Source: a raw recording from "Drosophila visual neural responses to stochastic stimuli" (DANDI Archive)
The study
The authors change ion channel expression in single cell types of the fly's motion-detection circuit and ask how the timing of excitatory and inhibitory inputs sets the speed tuning of motion detection. Tm3 neurons are excitatory medulla inputs to the direction-selective T4 cells, which respond to moving light edges.

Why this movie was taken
It is one of many recordings of Tm3 activity during visual stimulation, in control flies and in flies whose Tm3 cells express an added channel (slowpoke or NaChBac). Here a living female overexpresses the potassium channel slowpoke in Tm3. The single panel shows two-photon fluorescence (930 nm excitation) of GCaMP6f in Tm3 in the optic lobe, brighter when calcium rises. The clip covers 0 to 59.69 s in 195 frames, each an average of 4 raw frames, about 0.31 s apart. This assumes the stated 13 Hz rate; the series header says 3 Hz, taken to be an error. What was shown to the fly during the clip, and when, is not stored. Averaging hides fast changes. Frames appear already motion-corrected, so black margins or jumps may occur; stripes or uniform flicker are probably stray stimulus light. Contrast is fixed within the clip. Scale and orientation are not recorded. The clip was not chosen for its content.

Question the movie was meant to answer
Does Tm3 calcium fluorescence change over time in this fly, and if so where, when and how quickly?

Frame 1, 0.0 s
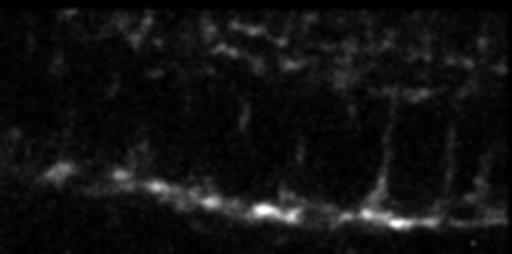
Tm3 neurons carry brightness-increase (ON) signals through the medulla, and here their arbors appear in a side-on slice that cuts across many repeated columns. From other work, each Tm3 gathers input, chiefly from the lamina cell L1, in distal medulla layers. It sends a neurite down to M9-M10, where its acetylcholine release excites T4 dendrites, and continues to the lobula. L1 releases glutamate, which inhibits, so light that quiets L1 lets Tm3 depolarise and calcium enter.

Slowpoke is a calcium- and voltage-gated potassium channel. Extra copies should hasten repolarisation and might make Tm3 responses briefer, shifting when T4 receives excitation. GCaMP6f reports the resulting calcium only indirectly, and no control fly appears here.

The continuous, beaded bright band is probably the proximal M9-M10 arbors, with neighbouring columns' swellings merging. Thin, faint neurites rise from it toward patchier, dimmer arbors that probably lie in a more distal layer; only some stay in the focal plane along their length. The band already fluoresces strongly and unevenly, but one frame cannot separate high calcium from more GCaMP or more membrane packed into the slice. Whether these cells are at rest or responding is therefore still open; this frame serves as the reference for later changes.

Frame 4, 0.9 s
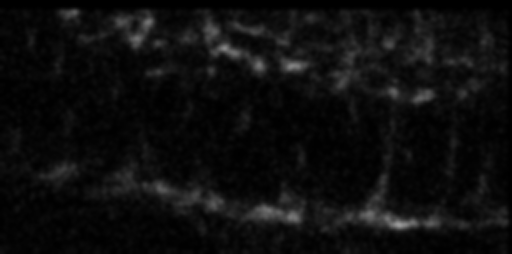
Calcium is probably falling in the Tm3 proximal arbors: fluorescence drops along nearly the whole presumed M9-M10 band, stepwise over 0.9 s, and the brightest swellings lose roughly half their signal while staying in place. The neurites rising from the band fade too. The first frame therefore probably caught these terminals above their resting calcium, which earlier was left open.

The distal arbors do not follow. Many brighten by 0.3 s, and several patches remain brighter than at the start while others dim, so a uniform drop in excitation light cannot explain the change. A slight focal shift could contribute to this mixed pattern.

A shared decline across many columns suggests a common cause, such as the end of a widespread ON response, though the stimulus is unknown. Calcium pumping and buffering plus GCaMP6f's own decay could give this sub-second time course. Extra slowpoke might hasten repolarisation, but without a control its contribution cannot be judged.

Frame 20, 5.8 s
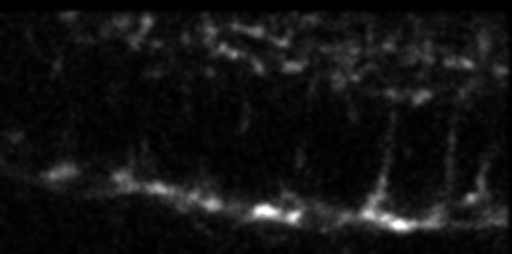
Tm3 calcium probably rises again in the proximal arbors after about 4 s near a low baseline. The presumed M9-M10 band dims a little further by 1.8 s, then only fluctuates weakly until 4.9 s. By 5.8 s swellings across many columns have brightened together, the strongest more than doubling, and neurites entering the band brighten too. This return supports the earlier reading that the first frame caught raised calcium.

The distal arbors respond less uniformly: some patches brighten while others barely change. The gap between the layers stays dark, arguing against stray light, although a small focal shift could add to the distal differences.

A shared rise within 0.9 s fits widespread ON input, with L1 inhibition relieved and Tm3 depolarising, but the stimulus is unknown. Voltage-gated calcium channels concentrated at output synapses could explain the stronger proximal signal. Overexpressed slowpoke evidently does not abolish these calcium rises; whether it shortens them cannot be judged here.

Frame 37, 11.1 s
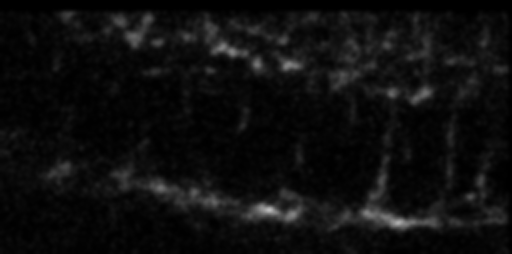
Tm3 terminals hold raised calcium for more than 4 s, then probably lose it quickly. The presumed M9-M10 band stays bright across many columns from 5.8 to 9.2 s with only small fluctuations, and is slightly dimmer at 10.2 s. By 11.1 s the swellings and the neurites entering them have dimmed sharply, a fall far too abrupt for bleaching.

Most distal arbors are also bright during this plateau, so many share the rise. At 10.5 s, as the band starts to fall, they brighten briefly together; by 11.1 s most are dimming too, while a central strip of patches stays brighter than during the plateau. A short distal signal when the drive stops could explain the burst, though a small focal shift remains possible.

In other work, Tm3 responds transiently to luminance steps (PMC12672718), so a plateau this long may reflect repeated ON inputs, blurred together by GCaMP6f and frame averaging; the stimulus is unknown. Once drive ends, repolarisation would close calcium channels and let extrusion dominate. Overexpressed slowpoke evidently permits seconds of elevated signal, but its effect on individual brief responses cannot be resolved here.

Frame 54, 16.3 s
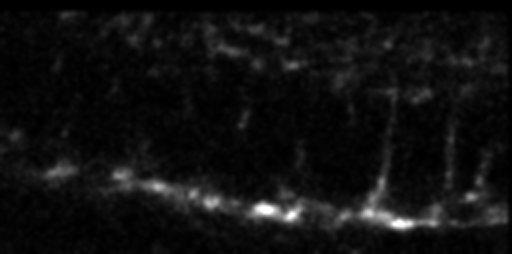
Tm3 proximal terminals finish clearing calcium and then load it again. The presumed M9-M10 band keeps fading until about 13.5 s, so 11.1 s was mid-decline: a steep drop followed by a weak tail while extrusion and GCaMP6f decay lag behind lost drive. By 14.5 s the band is only back to the level it had near 12 s. It then brightens strongly at 15.4 s across many columns, and is brighter still at 16.3 s; the neurites entering it follow.

Rises near 5 and 15 s and falls near 0 and 10 s suggest a cycle of roughly 10 s, probably set by alternating stimulus and rest periods, though the stimulus is unknown. A single ON step in each active period fits less well than repeated inputs, because the earlier plateau did not sag as a transient cell's step response should.

The distal arbors split. Patches in a central strip stay fairly bright through the trough and dim as the band rises, while the upper and lateral arbors begin to brighten with it. Off-target labelled OFF cells or layer-specific Tm3 calcium could explain the strip, but small focal shifts could too.

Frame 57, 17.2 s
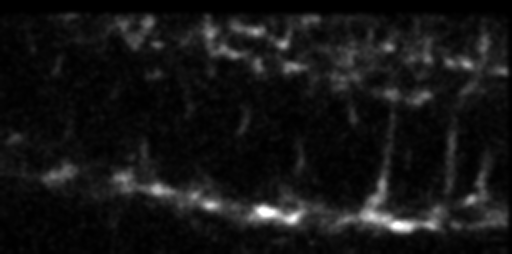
Tm3 proximal terminals hold their raised calcium. The presumed M9-M10 band stays bright across many columns from 16.3 to 17.2 s, with only small local fluctuations, so the rise that began near 14.5 s has levelled off into a plateau like the one after 5.8 s. Calcium entry and extrusion are probably near balance while drive continues.

The distal arbors are brighter at 17.2 s than at 16.3 s, but not through a smooth rise: many patches brighten at 16.6 s, partly fade at 16.9 s and brighten again. Because they can be bright while the band is high, the earlier suggestion that they do the opposite, as off-target OFF cells might, is weakened. Their calcium may fluctuate with local input, but many patches flicker together while short neurite segments change shape slightly, so small focal shifts probably contribute, and this distal change is weak evidence of a calcium response.

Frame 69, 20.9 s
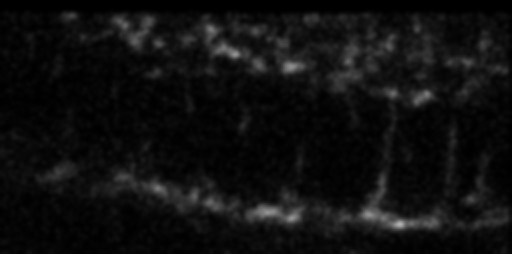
Tm3 proximal terminals probably lose their drive and begin clearing calcium, ending a plateau of roughly 5 s. The presumed M9-M10 band fluctuates without a trend from 17.2 to 20.3 s, then drops sharply across many columns by 20.9 s, and the neurites entering it fade too. Because the swellings keep their positions while dimming together, repolarisation and reduced calcium entry explain this better than tissue movement.

Falls near 0, 10 and now 20 s strengthen the case for a cycle of about 10 s, probably alternating stimulus and rest periods, though the stimulus remains unknown.

The distal arbors flicker through the plateau, then nearly all brighten together at 20.6 s, just as the band starts to drop, and most are already fading at 20.9 s. This repeats the burst at 10.5 s. It involves patches that otherwise follow the band, and it is far shorter than the low phase, so it is not a sustained opposite-phase response. A brief signal when the drive stops is possible, but similar jumps occur within plateaus, so small focal shifts remain as likely.

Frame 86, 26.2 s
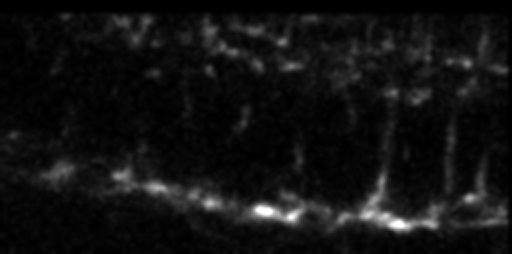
Tm3 proximal terminals clear calcium and then load it again, a third rise at about 25 s after those near 5 and 15 s. The presumed M9-M10 band keeps fading to a trough near 23.4 s. A few of its strongest swellings flare at 24.0-24.3 s but are dimmer again at 24.6 s. From 24.9 s many columns brighten together, most of the gain is complete by 25.5 s, and at 26.2 s the whole band, including weaker stretches, is bright, as are the neurites entering it. This strengthens the roughly 10 s cycle, probably alternating stimulus and rest periods, with an unknown stimulus.

The shared rise takes well under 1 s, as expected if common ON drive depolarises many Tm3 cells at once. The earlier flare in single swellings may be spontaneous or local calcium entry, or a momentary focal change, rather than the start of the response.

The distal arbors split: patches that stayed relatively bright through the trough change little or dim slightly by 26.2 s, while other patches and neurite segments brighten. Distinct Tm3 compartments or off-target cells could explain this, but the sharper neurite outlines suggest a focal shift contributes.

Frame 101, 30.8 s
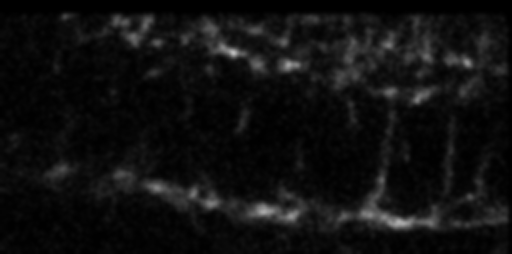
Tm3 proximal terminals hold raised calcium for about 4 s, then probably lose their drive between 30.2 and 30.8 s. The presumed M9-M10 band stays bright across many columns until 30.2 s, with a small dip at 29.2 s. Its swellings then dim together within about 0.6 s, and the neurite stretches closest to it fade too. Falls near 0, 10, 20 and now 30 s make an externally paced cycle likely, probably alternating light states. Slow calcium accumulation or bleaching would not reset so regularly.

Distal patches brighten as the band falls, but they also brighten at 29.2 s, when the band barely dips, and fade again by 30.2 s. Their latest gain is therefore little larger than their own flicker, and it only weakly supports an opposite-phase response. Small focal shifts that favour one layer over the other could explain much of it, but are less likely to produce the sharp drop shared along the band.

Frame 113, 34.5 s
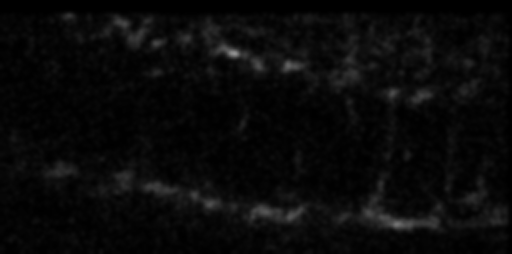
Tm3 proximal terminals keep clearing calcium and then probably stay near baseline. After the sharp drop at 30.8 s, the presumed M9-M10 band fades more slowly across many columns to a low at about 32.6 s, and the neurites entering it dim too. This repeats the earlier steep fall and slower tail, consistent with extrusion and GCaMP6f decay outlasting the lost drive.

The band and its neurites brighten at 33.8 s but are dim again at 34.5 s. That could be a brief calcium rise, but a momentary focal shift is as likely, so it is not yet the sustained rise that a roughly 10 s cycle predicts near 35 s.

Many distal patches now fade along with the band from 31.4 s, although the strongest stay visible. Their gain at 30.8 s was therefore short-lived, which further weakens the idea of a sustained opposite-phase OFF response. Because both layers dim, a small focal or excitation change may contribute.

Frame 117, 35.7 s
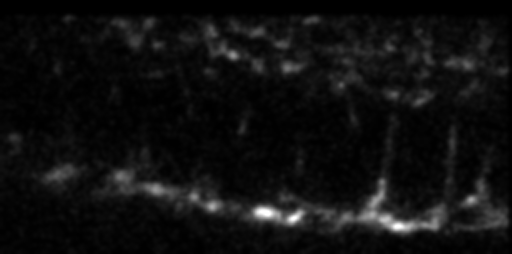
Tm3 proximal terminals load calcium quickly, the fourth rise after those near 5, 15 and 25 s. The presumed M9-M10 band first fades to a low at 35.1 s, so the brightening at 33.8 s was brief and not the start of this response. Swellings across many columns then brighten together by 35.4 s and further by 35.7 s, as do the neurites entering them, which fits a shared ON input depolarising many Tm3 cells at once.

Most of this rise takes about 0.6 s, much like the rise near 25 s, so abrupt loading is a regular feature of the cycle. Overexpressed slowpoke still permits fast calcium entry, though its effect cannot be measured without a control.

The distal arbors change little at 35.4 s, when the band is already rising. At 35.7 s further distal patches and mid-depth neurite segments appear, while patches already visible change less. These could be later or weaker calcium signals, but a small focal shift remains possible.

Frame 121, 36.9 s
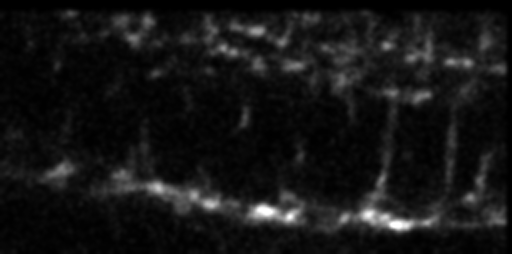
Tm3 proximal terminals hold the calcium they have just loaded. The presumed M9-M10 band brightens a little more by 36.3 s and then stays level across many columns to 36.9 s, so the fast rise has levelled off into a fourth plateau. Calcium entry and extrusion are probably near balance again while the drive continues, with an unknown stimulus.

The distal arbors keep brightening after the band has levelled off, from 35.7 s through 36.3 s, and stay bright to 36.9 s, in nearly every patch. This could be a slower calcium rise in the distal compartment, in phase with the terminals. However, from about 36.6 s the neurites also change which stretches are visible: the base of one loses its bright swelling while another's curved entry into the band appears, and new segments emerge elsewhere. Calcium alone would not redraw these outlines, so the tissue is probably shifting through the imaging plane and adding to the distal gain. Distal brightening during a proximal plateau nevertheless gives no support to a sustained opposite-phase response.

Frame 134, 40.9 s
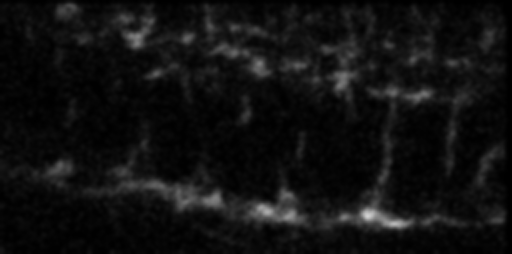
Tm3 proximal terminals probably lose their drive again between 40.3 and 40.9 s, ending a plateau of about 5 s. Swellings across many columns of the presumed M9-M10 band dim together, and the neurites entering it fade too. Falls near 0, 10, 20, 30 and now 41 s fit the roughly 10 s cycle, so repolarisation and reduced calcium entry remain the likeliest cause.

The plateau itself does not sag. Between 36.9 and 38.2 s some strong swellings dim while another brightens, and the band's total signal stays level until 40.3 s. Over the same second the bases of the neurites are redrawn, new neurite segments and distal patches come into view, and these outlines then persist. The tissue has therefore settled at a different depth relative to the imaging plane, and signal levels before and after should be compared cautiously.

The distal arbors brighten further during the plateau, and nearly all dim with the band at 40.9 s. In this plane the distal and proximal compartments of Tm3 probably gain and lose calcium together, which argues against a general opposite-phase response.

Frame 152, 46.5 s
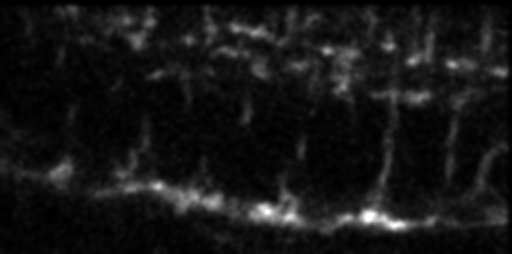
Tm3 proximal terminals finish clearing calcium and then load it again, a fifth rise at about 45 s. The presumed M9-M10 band keeps dimming after the sharp drop at 40.9 s, and stays low with small fluctuations through 44.6 s. Swellings across many columns then brighten strongly together by 45.5 s and further by 46.5 s, as do the neurites entering them. Rises near 5, 15, 25, 35 and 45 s now make an externally paced ON drive very likely, though the stimulus is unknown. The strong response this late argues against marked bleaching or lasting adaptation of Tm3 calcium entry, even with extra slowpoke.

This time the distal arbors largely follow: most patches fade through the trough, and several patches and short neurite segments brighten alongside the band. Tm3 distal arbors probably share the ON calcium rise here, although a few patches that stood out in the trough do not gain. A small focal shift could affect which patches appear, but the in-phase change argues further against a general OFF-like distal response.

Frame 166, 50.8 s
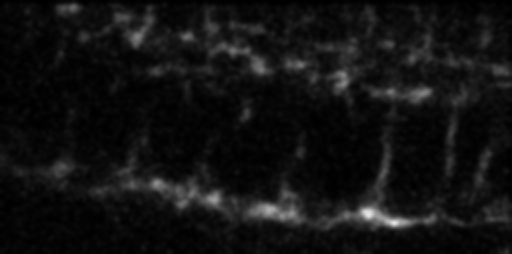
Tm3 proximal terminals hold raised calcium until about 50.2 s, then probably lose their drive and begin clearing it by 50.8 s. Across many columns, swellings of the presumed M9-M10 band fluctuate only slightly during this plateau of roughly 5 s, then dim together within about 0.6 s. The neurites entering the band mostly fade too. Like the earlier plateaus it shows no consistent sag, so there is no sign that adaptation or slowpoke current wears the response down while the drive lasts. The strongest swellings still outshine the rest, and clearance is probably incomplete. A sixth fall, near 51 s, keeps to the roughly 10 s cycle and again points to external pacing, though the stimulus is unknown.

The distal arbors stay high alongside the band through the plateau. At the drop most of the upper and lateral patches fade with it, while a central strip of patches brightens briefly or holds. That strip may carry a distinct signal, perhaps from off-target cells, but a small focal shift could also redistribute the signal.

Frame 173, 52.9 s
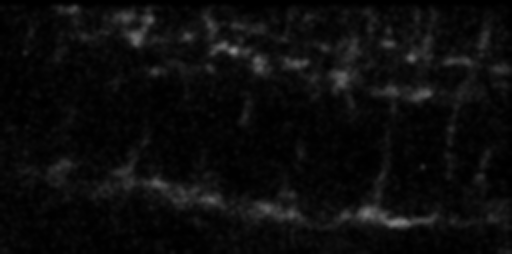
Tm3 proximal terminals keep clearing calcium, which confirms that clearance was incomplete at 50.8 s. Across many columns, swellings of the presumed M9-M10 band dim in small steps through 52.9 s. This fall has a time constant of about 1 s, roughly twice as long as most earlier falls, which ran at about 0.4-0.6 s. GCaMP6f itself releases calcium at about 1-5 per second at room temperature (PMC5138832), so the indicator could set the pace of the earlier falls; the longer one leaves more room for gradual extrusion or weak residual depolarisation. The different depth now in view could also sample slower stretches of arbor.

The neurites entering the band fade over about the same time, as expected if the indicator or a shared residual drive sets the pace, though focus also affects them.

Many distal patches dim by 51.4 s and then mostly fluctuate, while a few are again distinct at 52.9 s. They now rival the band mainly because the band has faded. Their persistence suggests higher resting signal or more indicator there, and gives little support to a general opposite-phase response.

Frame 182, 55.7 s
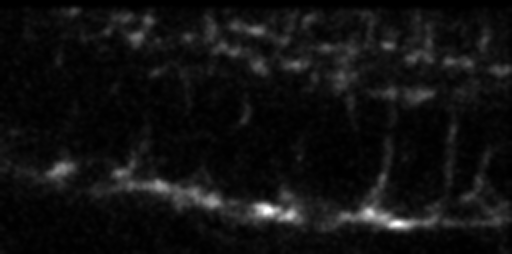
Tm3 proximal terminals load calcium quickly again, a sixth rise after those near 5, 15, 25, 35 and 45 s. The presumed M9-M10 band stays low with weak fluctuations through 54.8 s and brightens slightly by 55.4 s. Swellings across many columns then brighten sharply together by 55.7 s, as do the neurites entering them. This single step of about 0.3 s carries the band past halfway to its earlier plateau level, close to the limit set by frame averaging and GCaMP6f's own rise, so calcium entry may be faster still. The onset is quicker than the last fall, as expected if channels open abruptly on a shared ON input, whereas the fall is also slowed by calcium leaving the indicator; the stimulus remains unknown.

The distal arbors respond in part: additional patches and neurite segments appear at 55.7 s, while several patches that stood out in the trough stay similar or dim. Some distal compartments probably share the ON rise, but changed neurite outlines suggest a small focal shift contributes.

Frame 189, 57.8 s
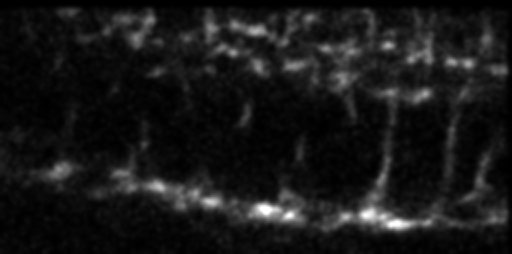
Tm3 proximal terminals finish loading calcium and hold it, entering a sixth plateau. Across many columns, swellings of the presumed M9-M10 band keep brightening from 55.7 to about 56.6 s, so the abrupt step at 55.7 s was only the first two-thirds of the rise. They then stay bright to 57.8 s with small fluctuations. Calcium entry and extrusion are probably close to balance again while the unknown drive continues.

The distal arbors reach their high later and unevenly. Many patches dim slightly at 56.0 s, brighten strongly by 56.6 s, weaken at 57.2 s and are brightest at 57.8 s, as are several neurite stretches between the layers. A similar distal lag followed the rise near 35 s, so distal calcium may build later, perhaps because its channels or buffering differ from those at the output terminals. However, patches and neurites flicker together and some neurite segments become newly visible, so small focal shifts probably contribute. Distal brightening during this plateau again argues against a general opposite-phase response.

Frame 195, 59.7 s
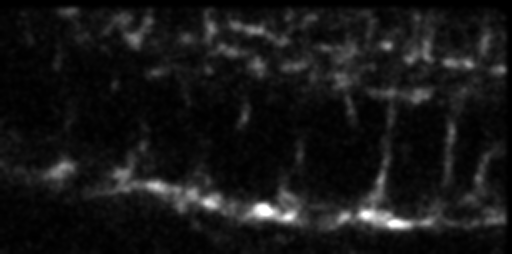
Tm3 proximal terminals keep holding raised calcium as the clip ends. Swellings across many columns of the presumed M9-M10 band stay bright through 59.7 s with only small fluctuations, about 4 s into the sixth plateau. Calcium entry and extrusion therefore probably remain near balance under continued drive. Earlier plateaus lasted about 5 s, so the next fall would be expected near 61 s, beyond this recording.

The distal arbors also stay raised. Many patches dim from their peak by 58.2 s and flicker, partly recovering near 59.1 s, but at 59.7 s their overall signal is still nearly twice its level in the last trough. Distal Tm3 calcium therefore probably holds through the plateau as the terminals do, with the 57.8 s peak a flicker on top, to which small focal shifts may contribute.

Across the clip, the firm result is proximal calcium cycling about every 10 s, with most distal arbors following less cleanly. Slowpoke's contribution cannot be judged without a control.

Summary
Tm3 neurons relay brightness increases through the medulla. From other work, light quiets L1, relieving its glutamatergic inhibition; Tm3 then depolarises, calcium enters its terminals, and acetylcholine excites T4 (PMC5413067, PMC5435463). Here calcium in the presumed M9-M10 arbors cycled every 10.0 s, together across many columns. It was raised at 0 s, fell by 0.9 s, and rose again near 5, 15, 25, 35, 45 and 55 s. Each completed raised phase lasted a little over 5 s without a consistent sag and ended in a sharp drop near 10, 20, 30, 41 and 51 s; the sixth was still high at 59.7 s. The signal swung nearly threefold. Neurites entering the band followed, and so, less cleanly, did most of the presumed distal arbors; one central strip of distal patches hardly followed. Between about 36.6 and 38 s the tissue shifted to a different depth and distal cycling then looked clearer, but the cycle itself kept its timing. Neither that shift nor bleaching explains it. Such regular, shared timing points to an external drive, probably alternating stimulus and rest periods.

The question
Yes: Tm3 calcium fluorescence clearly changes in this fly, most strongly along the proximal band and its neurites, and in phase in most distal arbors. Strong signal at 17.2 and 59.7 s contrasts with the low at 34.5 s; 50.8 s catches a fall under way. Every rise covers most of its range in about 0.3-0.9 s, close to the limits of averaging and GCaMP6f. Falls have a time constant of about 0.4-0.6 s, except about 1 s for the last one. The answer is clear for proximal timing, good for most distal arbors, and open for the central strip, where small focal shifts intrude. All times assume 13 Hz. Two control flies and one NaChBac fly of the same dataset show the same 10 s cycle with swings of about threefold, so neither the cycle nor its size needs slowpoke; two other slowpoke flies show little clear cycling. The movie cannot show which stimulus drove the cycle, and single flies cannot show what slowpoke changed.

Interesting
1. Proximal calcium stays raised for about 5 s and recurs without progressive loss, although Tm3 responds transiently to luminance steps (PMC12672718). Repeated brief inputs blurred together are therefore likelier than one sustained step; plateaus in the two control flies carry second-scale fluctuations that fit this. The plateau is certain, its cause is not. Log the stimulus, image faster, and compare single light steps in control and slowpoke flies.

2. The falls are about as slow as GCaMP6f's own calcium release, 1-5 per second at room temperature (PMC5138832), so most of them say little about extrusion. The slower last fall (50.8-52.9 s) might reflect residual depolarisation, or the different depth then in view. Pair voltage imaging with a faster calcium indicator, and measure release with an acetylcholine sensor.

3. The distal arbors brighten briefly, for about 0.3-0.6 s, as the band begins to fall (10.5, 20.6, 30.5 s), and a central strip persists through troughs (34.5 s). No distal region shows sustained opposite-phase calcium. A short signal at the end of drive, or off-target cells, is possible. Confidence is low: similar distal flicker occurs within plateaus without a match in the band, whereas in the controls both layers fluctuate together, so focus is a likely contributor. Volumetric imaging with a calcium-insensitive second marker and sparse labelling would test this.

